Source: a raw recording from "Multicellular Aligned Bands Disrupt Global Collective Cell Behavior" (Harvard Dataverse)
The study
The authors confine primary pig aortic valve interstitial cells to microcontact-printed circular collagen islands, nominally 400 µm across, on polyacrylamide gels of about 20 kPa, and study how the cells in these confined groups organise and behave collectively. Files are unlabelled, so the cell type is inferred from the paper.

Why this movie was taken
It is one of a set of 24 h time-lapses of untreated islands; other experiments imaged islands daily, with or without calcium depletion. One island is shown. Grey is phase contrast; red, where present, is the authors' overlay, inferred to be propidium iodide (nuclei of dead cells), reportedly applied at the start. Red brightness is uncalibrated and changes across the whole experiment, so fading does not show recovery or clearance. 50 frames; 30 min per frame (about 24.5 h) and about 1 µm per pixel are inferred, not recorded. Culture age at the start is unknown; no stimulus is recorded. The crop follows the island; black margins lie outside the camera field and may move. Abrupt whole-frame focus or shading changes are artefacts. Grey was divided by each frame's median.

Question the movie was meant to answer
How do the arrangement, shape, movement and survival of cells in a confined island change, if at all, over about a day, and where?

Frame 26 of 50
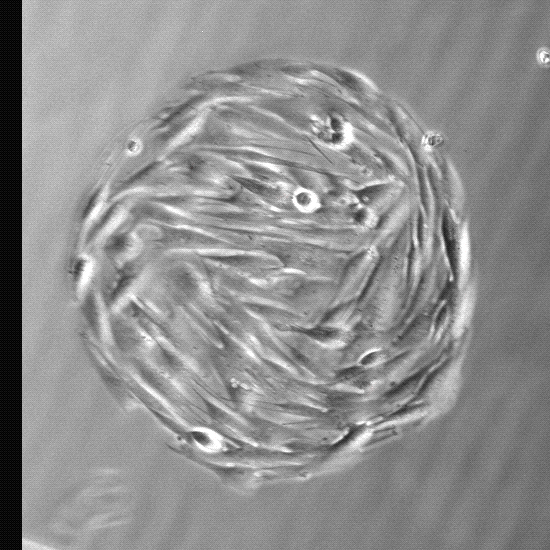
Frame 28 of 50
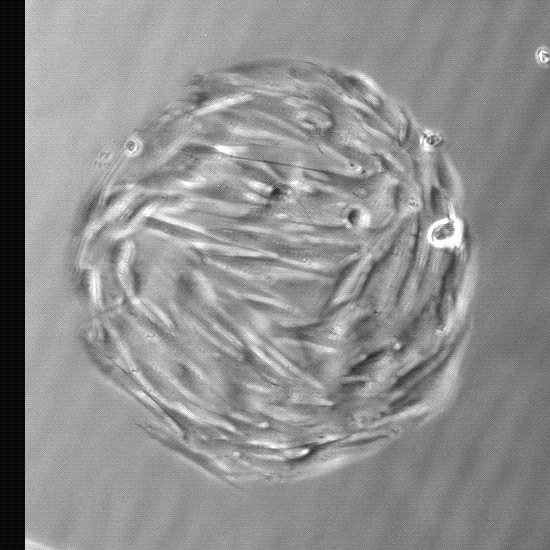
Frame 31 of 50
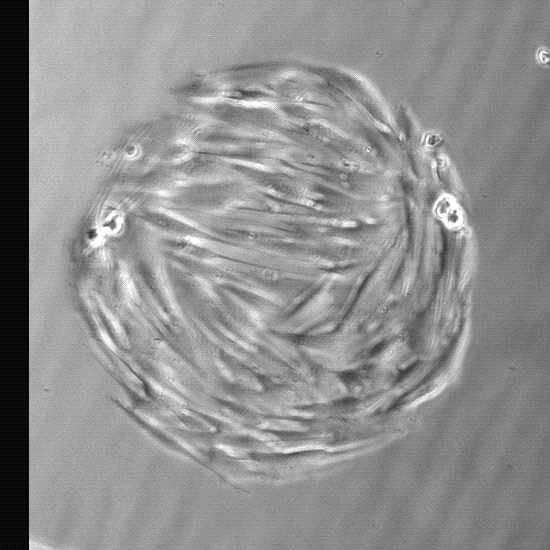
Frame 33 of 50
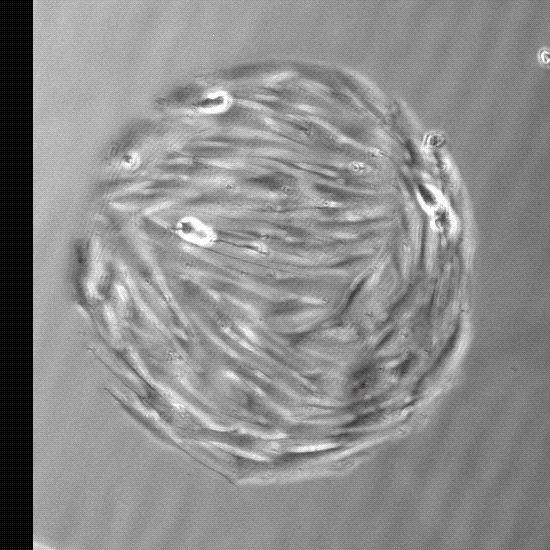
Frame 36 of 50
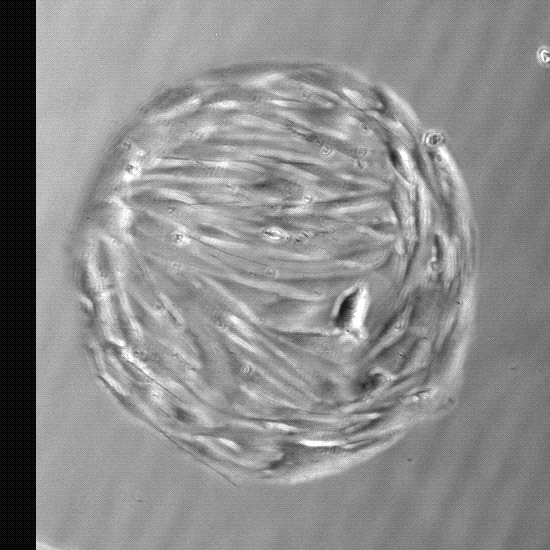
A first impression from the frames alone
Rim cells circulate anticlockwise around an interior that does not turn, first clear after an abrupt disturbance. From about frame 26 the edge-aligned belt streams anticlockwise at roughly 5-9 µm/h on the inferred scale, while the interior domains keep their orientation. The two layers must therefore slide past each other. A small round body at the upper-right margin stays in place from frame 26 to frame 50 as rim cells pass, which argues against image drift. Three sister islands showed no comparably consistent drift. Frame 26 also brings a focus shift and the loss of loose bodies, so a medium change or a mechanical jolt could have released the flow. Equally, the earlier blur may have hidden it. Confinement, cell handedness, or chance symmetry breaking could each set the direction.

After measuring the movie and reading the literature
Rim cells drift one way in four islands
On small round collagen islands, pig heart-valve cells at the edge drift on average anticlockwise in the second half of all four movies opened (clearly in three, weakly in one), while the deeper cells show no clear net turning.

The tests that would settle the cause could not be run: many independent islands, a chirality-reversing treatment, and a check of image orientation. The source paper could not be opened either. What follows is therefore a description of four movies with an untested explanation.

In the main island, rim cells move past fixed surroundings with a net anticlockwise bias in frames 26-50. The outermost ring averages +3.50 px per frame, about 7 µm/h on the inferred scale, and speed falls gradually to zero at 115-150 px depth. Forty of 42 angular windows and all 24 frame pairs agree. Optical flow gives a lower +2.77 with the same sign. This is biased traffic, since 16% of windows move clockwise, and no sharp sliding boundary is seen.

Raw-data handling could have mattered. The authors' crop follows each island, my rings average over angle, and windows with poor matches are dropped. Sector-balanced means barely change the result, the main background does not rotate, and reversed, mirrored and blurred frames behave as real flow should. Only four movies were seen, so selection by the depositors cannot be excluded.

Two parts of the original finding fail. The flow does not switch on at frame 26: it rises gradually, with a best change point near frame 30. Island 5-1 has the same jump but was already flowing. Nor are sister islands free of drift. All four share the anticlockwise sign late in the movies, but only three of four are individually clear; in island 6-2 the flow fills only part of the rim. Before frame 26, only two of four show it clearly.

All four islands also share a handed tilt of 5-7 degrees late on, which survives smoothing. Tilt and flow do not follow each other in time, however: main tilt falls while flow rises, and island 8-2 is tilted before it has net flow. Tilt is thus compatible with handedness but is no evidence that it drives the current.

An intrinsic left-right bias is the best explanation, at about 55%; chance agreement, one in eight, is the main rival. This would be a new case of a known kind. The nearest opened work describes handed tilt with matching outer-edge migration on rings, and another postulates anticlockwise streaming along boundaries for fibroblasts, although the ring review lists fibroblasts as clockwise. What is left as new is the ring-resolved flow and tilt in these four full discs. Absolute direction remains uncertain because the optics may mirror the image.

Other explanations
1. Each island picks a direction by chance. For: only four islands, one weak. Against: 4/4 agree. Not excluded; about 30%.

2. A shared external or positional cue (gel, seeding, dish handling). For: one experiment; the early flow profile peaks at a similar angle, near 150-160 degrees, in three islands (a check plot). Against: a uniform push would cancel around a circle, and sector-balanced means stay positive late in all four. About 12%.

3. The frame-26 disturbance released the flow (onset only). For: loose bodies vanish; flow is also higher after 26 in 8-2 and 6-2. Against: 5-1 has the same jump and already flowed before it; the main rise begins in one ring before 26 and peaks well after. But 5-1 optical flow falls from 2.80 to 1.26, so 'unchanged by the jump' holds only for the correlation method. About 15%; not excluded for the main movie.

4. Early blur hid existing flow (onset only). For: strong simulated defocus lowers the late speed from 3.46 to 2.26. Against: similarly soft frames of 5-1 show clear flow. About 15%.

5. Image rotation or drift. Against: main background tensor about 0; optical flow 32-50 px outside is +0.25 late in the main movie and at most 0.63 (5-1). Nearer the edge (12-28 px) optical flow read up to 1.30, which I attribute to its window overlapping the rim. About 2% for the main movie.

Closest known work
Nearest, passages opened: PMC7449703, review of cell chirality in the cardiovascular system. Same: on ring micropatterns cells align with a handed tilt and migrate at the outer boundary in the matching direction, anticlockwise for anticlockwise-biased types. Differs: rings; the passages returned did not report valve interstitial cells; fibroblasts are listed as clockwise.

PMC9922260 (passages opened). Same: postulates preferential anticlockwise migration of human fibroblasts along a pattern boundary and cites biased streaming on stripes and rings. Differs: rectangles, alignment and actin measured.

PMC10942803 (passages opened): C2C12 myoblasts on rings, anticlockwise alignment reversed by latrunculin A. Differs: cell type, geometry, focus on organelles.

PMC8478414 (passages opened): embryonic fibroblasts in discs align radially at the edge; no handed flow in the passages returned.

PMC9943890 and PMC8854302 (title and opening only): epithelial colony rotation; theory of edge currents in confined active nematics.

Not obtained: the 2011 ring-pattern paper and a remembered paper on chiral edge currents in nematic monolayers (searched).

Left as new: a ring-resolved description of edge flow and tilt in four full-disc islands, inferred to be valve interstitial cells on soft gel.

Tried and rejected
- Frame-26 jump as a general trigger: not supported, because 5-1 flowed before it.
- Blur as the full reason for weak early flow: not supported.
- Whole-image rotation: rejected for the main movie.
- Sharp slip plane: not seen; graded decay.
- Late sharpening as the source of tilt: rejected by heavier smoothing.
- Tilt growth as the driver of flow: not supported; timing disagrees in the main movie and 8-2. My earlier draft overstated this.
- 'Interior does not turn' as a general rule: intervals at 115-150 px include zero in all four islands, early and late, but they are wide, and 8-2 read -1.39 at 85-115 px late, opposite to its rim.
- Results against the claim: 8-2 early structure tensor -0.19 and main -0.02; main early lag-2 and lag-3 correlation peaks at zero shift; shuffled order -0.50 rather than exactly zero; time-reversed early main flow -0.07, so no robust early flow.

